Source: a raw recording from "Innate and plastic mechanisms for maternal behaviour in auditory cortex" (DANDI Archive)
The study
The authors image calcium in excitatory or inhibitory neurons of the auditory cortex of female mice while playing pure tones, recorded pup distress calls, or calls morphed to be faster or slower. Virgin females are tested before and during co-housing with a mother and litter, to ask how much cortical sensitivity to pup calls is innate and how experience and oxytocin shape it.

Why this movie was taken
It is one of many recordings collected to compare call responses across mice and stages. This one is a baseline session: a pup-naive virgin female (C57BL/6), before co-housing. Pup calls morphed in tempo (changed interval between syllables) were played; sound times are not stored. One grey panel shows in vivo two-photon imaging of a calcium indicator (type not recorded) in excitatory neurons; a cell brightens as calcium rises with firing. The clip has 232 frames at about 3.9 per second, 0 to 59.14 s, cut from raw frames 122-355 of 1220. It is a centred running mean of 3 frames (0.8 s), lightly smoothed, at fixed contrast with gamma 0.7, so brief events are blurred. Motion and bleaching are not corrected; scale is not recorded; the picture may be rotated or mirrored. The excerpt was not chosen for its content and may be uneventful.

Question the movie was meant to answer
Do excitatory neurons in a naive female's auditory cortex change in brightness while tempo-morphed pup calls are played, and if so which cells and when?

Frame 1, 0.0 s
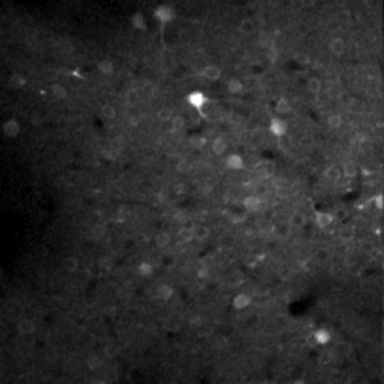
This is a plane of auditory cortex in a living mouse, where excitatory neurons carry a calcium indicator. When such a neuron fires, voltage-gated channels let calcium into the soma and dendrites. The indicator then brightens within a fraction of a second and, in similar preparations, fades over about a second as calcium is pumped out. Thalamic and cortical inputs carry sound to these cells, while local inhibitory neurons, not labelled here, limit how many fire. The experiment asks whether pup calls with altered syllable timing drive any of these cells in a female with no pup experience.

At the start, most neurons look quiet: many somata are faint rings, because the indicator fills the cytoplasm and is largely kept out of the nucleus. The haze between them is neuropil, the mesh of fine dendrites and axons, and the dark gaps are probably blood vessels or unlabelled cells. A few somata are evenly filled, and one near the upper centre is by far the brightest, with two processes visible. It could be firing, but heavy indicator expression, including indicator in the nucleus of an unhealthy cell, would look the same. One frame cannot separate these; a rise and decay would reveal activity.

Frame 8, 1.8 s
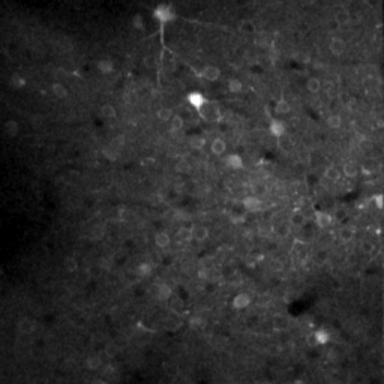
The neuron at the upper edge fires here, the first clear event of the recording. From about 1.0 s its forked dendrite and long thin side branches light together with the soma, which gains nearly half its signal by 1.8 s. Back-propagating spikes that open calcium channels through the whole cell explain this joint rise; its neighbours keep their places and outlines.

The small branched structure at upper left and the evenly filled soma at the far left edge fade over the same period, each with a time constant of about 1.4 s. That pace suits calcium being pumped out after firing that began before the clip, although this is a guess. One ring-shaped soma below the brightest neuron sharpens during the first second, so a slight change of focus may also contribute there.

By 1.8 s many thin processes in the lower field and near the right-hand cells begin to brighten, and almost nothing dims against them. Many dendrites or axons are therefore probably becoming active together, which refocusing would not produce so one-sidedly. The brightest neuron stays high, consistent with heavy expression or sustained calcium, although its saturated soma could hide changes.

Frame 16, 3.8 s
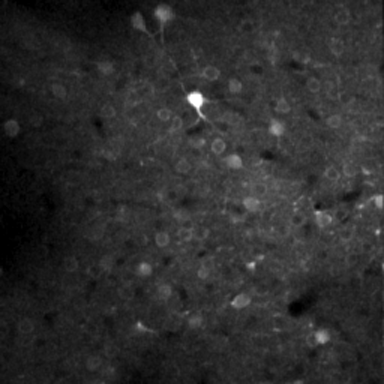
A large part of the network's neuropil becomes active at once, the broadest event so far. Between 1.8 and 2.3 s fine neurites brighten across the well-labelled tissue and the haze between cells rises by about a fifth; it has largely fallen back by 3.8 s. About 43% of the area is brighter than when the tissue is quiet and under 1% is dimmer, while cells stay in place. A new focal plane should trade gains for losses, so calcium entering many dendrites and axons together is the better explanation. Neuropil signals generally follow local network activity (PMC6664352).

The wedge-shaped structure in the lower centre and a small tapered one below it brighten several-fold with the surge, then partly fade. The upper-edge neuron loses its fine branches within about a second while its soma decays more slowly, as expected after spiking.

At about 2.8 s the tapered soma beside it starts to rise, together with the brightest neuron, whose processes on both sides light by 3.3 s. The two cells may share input, although one coincidence is weak evidence. A call, a spontaneous event or a change in arousal could each have recruited the neuropil; sound times would be needed to choose.

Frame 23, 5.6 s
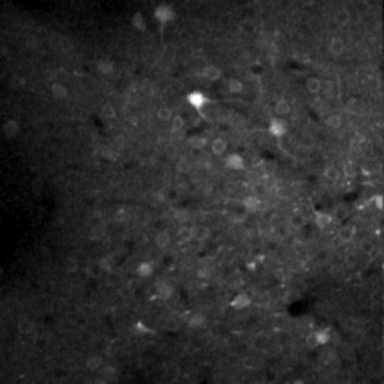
The neuropil becomes active again, more weakly, while cells that fired earlier clear their calcium. Around 5.1 s the haze and many fine neurites brighten across the field, by roughly a third as much as at 2.3 s, and almost nothing dims. The wedge-shaped structure, the small tapered one in the lower field and a round lower-left soma rise with it. This pattern favours a second wave of shared activity over tissue movement.

The round neuron below and to the right of the brightest cell then brightens by about a fifth, with a descending process and a fine sideways one visible by 5.1 to 5.6 s. A weak burst of spikes invading its dendrites probably explains this, and the faint signal makes the exact order of the branches unreliable.

Meanwhile the brightest neuron slowly dims and its thick lower process thins, and the tapered upper soma loses its process. Both had risen together, and their joint fading fits calcium clearance after that event. The far-left soma also dims, probably for the same reason. No sound times link any of this to a call.

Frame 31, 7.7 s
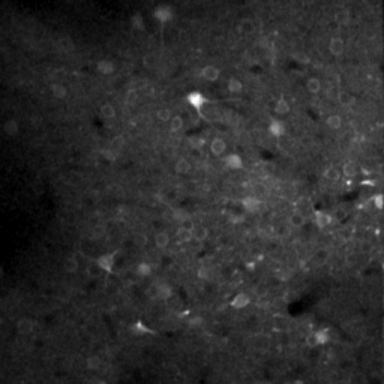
One neuron in the lower left fires here. Its soma starts to rise near 6.9 s and has about doubled by 7.7 s, with several dendrites visible at the same time. Back-propagating spikes opening calcium channels throughout the cell produce such joint brightening, and the adjacent round soma does not flare with it. Ring-shaped somata across the field show no consistent sharpening, so refocusing is a poor explanation.

Its firing falls on another small wave of neuropil activity, centred near 7.2 s. Neurites at the right brighten from about 6.7 s, the tapered structure in the lower field reaches one of its higher peaks, and almost no structure dims against them. The wedge-shaped structure, lower at 6.4 s, recovers modestly by 7.4 s. The lower-left cell may therefore have been recruited by input that also drove these processes.

The round neuron below and right of the brightest cell loses its sideways process and returns toward its resting level, as calcium from its weak event is cleared. The neuropil has now surged at about 2.3, 5.1 and 7.2 s; this could follow repeated calls or an internal rhythm, and sound times are needed to decide.

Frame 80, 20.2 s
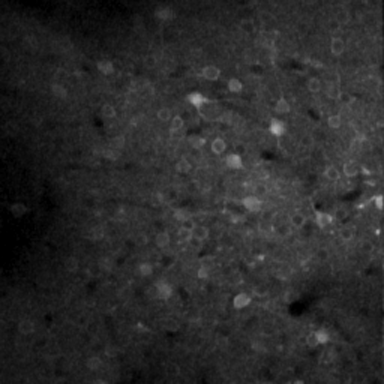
The network shows two scales of activity: single excitatory neurons fire, and twice the neuropil brightens broadly. The 7.7 s lower-left neuron decays within about a second. The wedge-shaped structure peaks near 9.0 s, and the round neuron below and right of the brightest cell flares at 9.5 s with three dendrites. The neuron beside the dark gap at centre right peaks in soma and processes at 13.1 s and falls with a time constant near 0.8 s; a round lower-left soma peaks at 12.8 s. The round neuron repeats at about 16.1 s and clears over several seconds.

Fine neurites and haze brighten across the field at 14.8 s, by about 14%, and at 18.2 s, by about 10%. Very little dims, so shared dendritic or axonal calcium is more likely than refocusing. At 18.4 s a branched lower neuron flares within the second surge, while most other cells do not, so the neuropil may report inputs too weak to make most local somata fire.

The brightest neuron has halved, so expression alone cannot explain its level. Sparse firing is typical of awake auditory cortex, where sounds drive fewer than 5% of neurons strongly at any instant (PMC2214813). These events could be call-driven or spontaneous.

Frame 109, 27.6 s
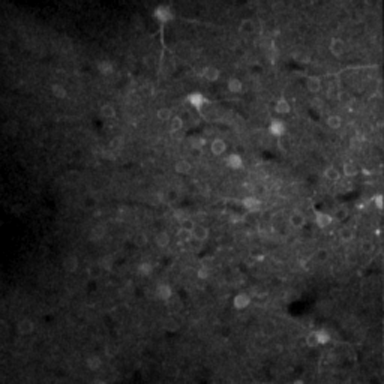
Single excitatory neurons keep firing one after another while their neighbours stay quiet. The long-bright upper neuron and its lower process brighten together from 20.5 s, peak near 21.2 s and then partly fade, so calcium transients ride on its high baseline. The round neuron below and to its right flares at 22.8 s with the three dendrites seen at 16.4 s, and has lost most of its dendritic signal by 24.1 s. From about 25.3 s the upper-edge neuron lights a wide, branching arbor with its soma; it peaks at 26.4 s and the arbor has largely faded by 27.6 s. These are the same branches it lit at 1.8 s, so this is a repeat event in the same cell.

Because nearby ring-shaped somata hold steady, back-propagating spikes, probably short bursts, are the best explanation.

A small tapered structure in the lower field also peaks at 21.5 s and decays over several seconds. Only small neuropil rises, about 5 to 7%, occur near 21 and 25 s. A long neurite at upper right is clear at 27.6 s, its soma unseen, so its source is unknown. The repeats could follow calls or be spontaneous.

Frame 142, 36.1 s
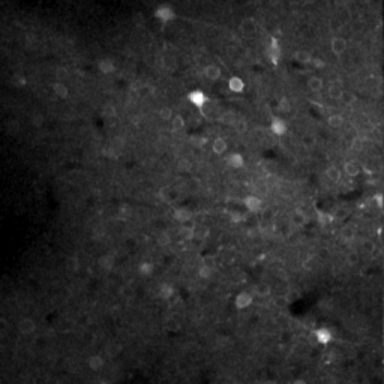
Sparse firing continues, but several excitatory neurons now overlap in time, including two that had been quiet. The long-bright upper neuron flares at 29.2 s with dendrites on opposite sides of its soma. The soma stays high to 36.1 s, and its dendrites recover at 33.3 s, suggesting repeated bursts whose calcium does not fully clear, though saturation hides the detail. The lower-right neuron leaves its low baseline near 29 s. At 30.5 s the round neuron and the upper-edge neuron light their dendrites together, having begun within about 0.3 s of each other.

At 33.3 s a soma below the round neuron, another at lower left and the wedge-shaped structure all peak in the same frame, and are dimmer by 34.8 s. The long upper-right neurite returns with them. This is the best case here for shared input to separate cells, although chance is not excluded.

Around 35 s the tissue shifts slightly sideways. The lower-right neuron rises again at that point; from about 35.8 s a compact soma beside the long-bright neuron brightens mainly in its cytoplasm, as expected of a healthy cell firing, and an elongated upper structure brightens with it. A call, spontaneous network activity or a change in arousal could produce such overlap.

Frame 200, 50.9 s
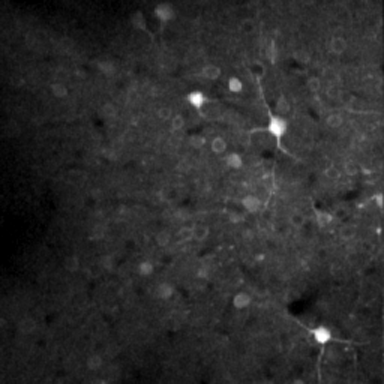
Single-cell firing now mixes with coordinated activity. Fine neurites brighten broadly at 37.1 s, raising the haze by about 12%, and again more weakly near 40 and 48.6 s. The compact soma peaks near 38 s at about four times its quiet level, then decays over several seconds. At 38.4 s the tapered upper soma and the long-bright neuron start to rise together, as they did at 2.8 s.

A round lower-left soma peaks at 43.3 s, rises again at 45.1 s, and then fades over about 5 s. The lower-right neuron, repeatedly active here, lights its widest arbor around 45.6 s. Then the long-bright, upper-edge and round neurons all begin to rise near 45.8 s; the first two light overlapping arbors at 47.1 s, while the round neuron rises only modestly. The compact soma flares again at 49.4 s, and the round neuron at 50.9 s with its usual dendrites and a thin segment below, probably a continuation of one of them.

Most fine dendrites of the long-bright neuron fade within about a second while its soma stays bright to 49.9 s; calcium is expected to clear faster from thin branches than from the larger soma (PMC6664352). The joint onset at 45.8 s suggests shared input, but the other peaks are staggered, and the trigger remains unknown.

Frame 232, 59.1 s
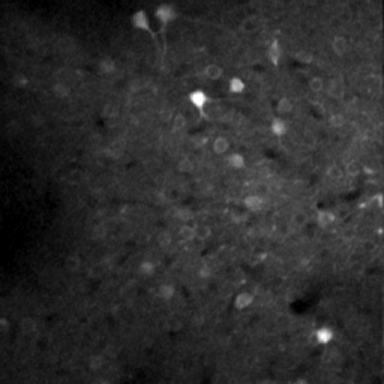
Excitatory neurons keep firing to the end of the clip, some alone and two neighbours together. After its 50.9 s flare, the round neuron has lost most of its dendritic signal by 52.2 s. The compact soma above and to its left rises from 52.7 s, peaks near 54.0 s with one thin process, and decays over several seconds with a smaller rise at 55.8 s. The long-bright neuron sinks to a low level by 53.8 to 55.0 s, then fires strongly: by 55.6 s it lights dendrites on opposite sides, which largely fade by 57.3 s while its soma stays saturated. Such a dip and recovery confirm that its brightness follows calcium, not expression alone.

The tapered upper soma rises with it from about 55 s, to over six times its quiet level, with a process running toward the long-bright cell. It also rose with that cell at 2.8 and 38.4 s, so shared input is plausible. The upper-edge neuron follows at 57.3 s, and the tapered soma peaks again at 58.6 s. The tissue moves most at 53 to 57 s, but these rises are far larger than the changes in nearby cells.

Overall, some neurons in this naive female fire repeatedly while most stay quiet. Whether calls drive them needs the missing sound times and repeated trials.

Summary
In this patch of auditory cortex, spikes open calcium channels in excitatory neurons, the indicator brightens, and pumps then clear the calcium, often with a time constant of about 1 to 2 s. More than a dozen somata showed transients, but only some repeatedly. The long-bright upper neuron was high at 0 to 3.8 s, low at 20.2 s, and flared near 21, 29, 39, 47 and 56 s. The round neuron to its right flared near 9.5, 16.1, 22.8, 30.7 and 50.9 s, and the upper-edge neuron near 1.8, 26.4, 31, 47 and 57.3 s. The compact soma was nearly silent for 35 s, then peaked near 38, 49.4 and 54 s. Most ring-shaped neighbours stayed steady. On top of this sparse firing, fine neurites and haze brightened across the labelled tissue at about 2.3, 14.8, 18.2, 37.1 and 48.6 s, by 10 to 20%, with smaller waves between. Brightening vastly outweighed dimming and cells kept their places, so shared activity of many dendrites and axons explains these surges better than tissue movement. Inhibition probably helps keep somatic firing sparse, but it was not imaged.

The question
The movie answers it partly. Excitatory neurons in this naive female clearly change in brightness: those above, the tapered soma (3.6, 38.7, 55.8 and 58.6 s), the lower-left soma (33.3 and 43.3 s), the lower-right neuron (from 29 s, largest near 45.6 s) and the centre-right neuron (13.1 s), among others. Many peaks are staggered, but some cells start together, as at 32.5 to 32.8 and 45.8 s. The movie cannot show whether calls, or a particular tempo, caused any of this: sound times are missing, and the neuropil surges have no fixed interval. Another baseline recording and a co-housed one from the same mouse show neuropil surges of similar size, but calls were played in those too, so they are not silent controls. Brief or weak responses may also be lost to smoothing.

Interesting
First, the neuropil repeatedly surges while few local somata fire. It might report incoming activity that inhibition keeps most cells from following, a call response, or a change in arousal. I am confident of the surges, and their cause is a guess. Sound times, with pupil and locomotion records, would test it.

Second, the tapered soma started to rise with the long-bright neuron at 2.8, 38.4 and 55 s, more often than shifted timings would predict, yet each cell also fired without the other. Shared input is plausible, but many pairs could be compared and there are few events. Correlations over the full recording, with the processes traced in several planes, would decide.

Third, the compact soma switches from near silence to repeated large events from 35.8 s, starting with an elongated upper structure. This could reflect a preferred call or a change in arousal. The firing is quite certain; a shared cause is not, since the tissue shifted slightly near 35 s. Likewise, the long-bright soma stays high after its fine dendrites fade, through continued firing or slower clearance in the larger soma; unsaturated imaging with targeted electrical recording would separate these.

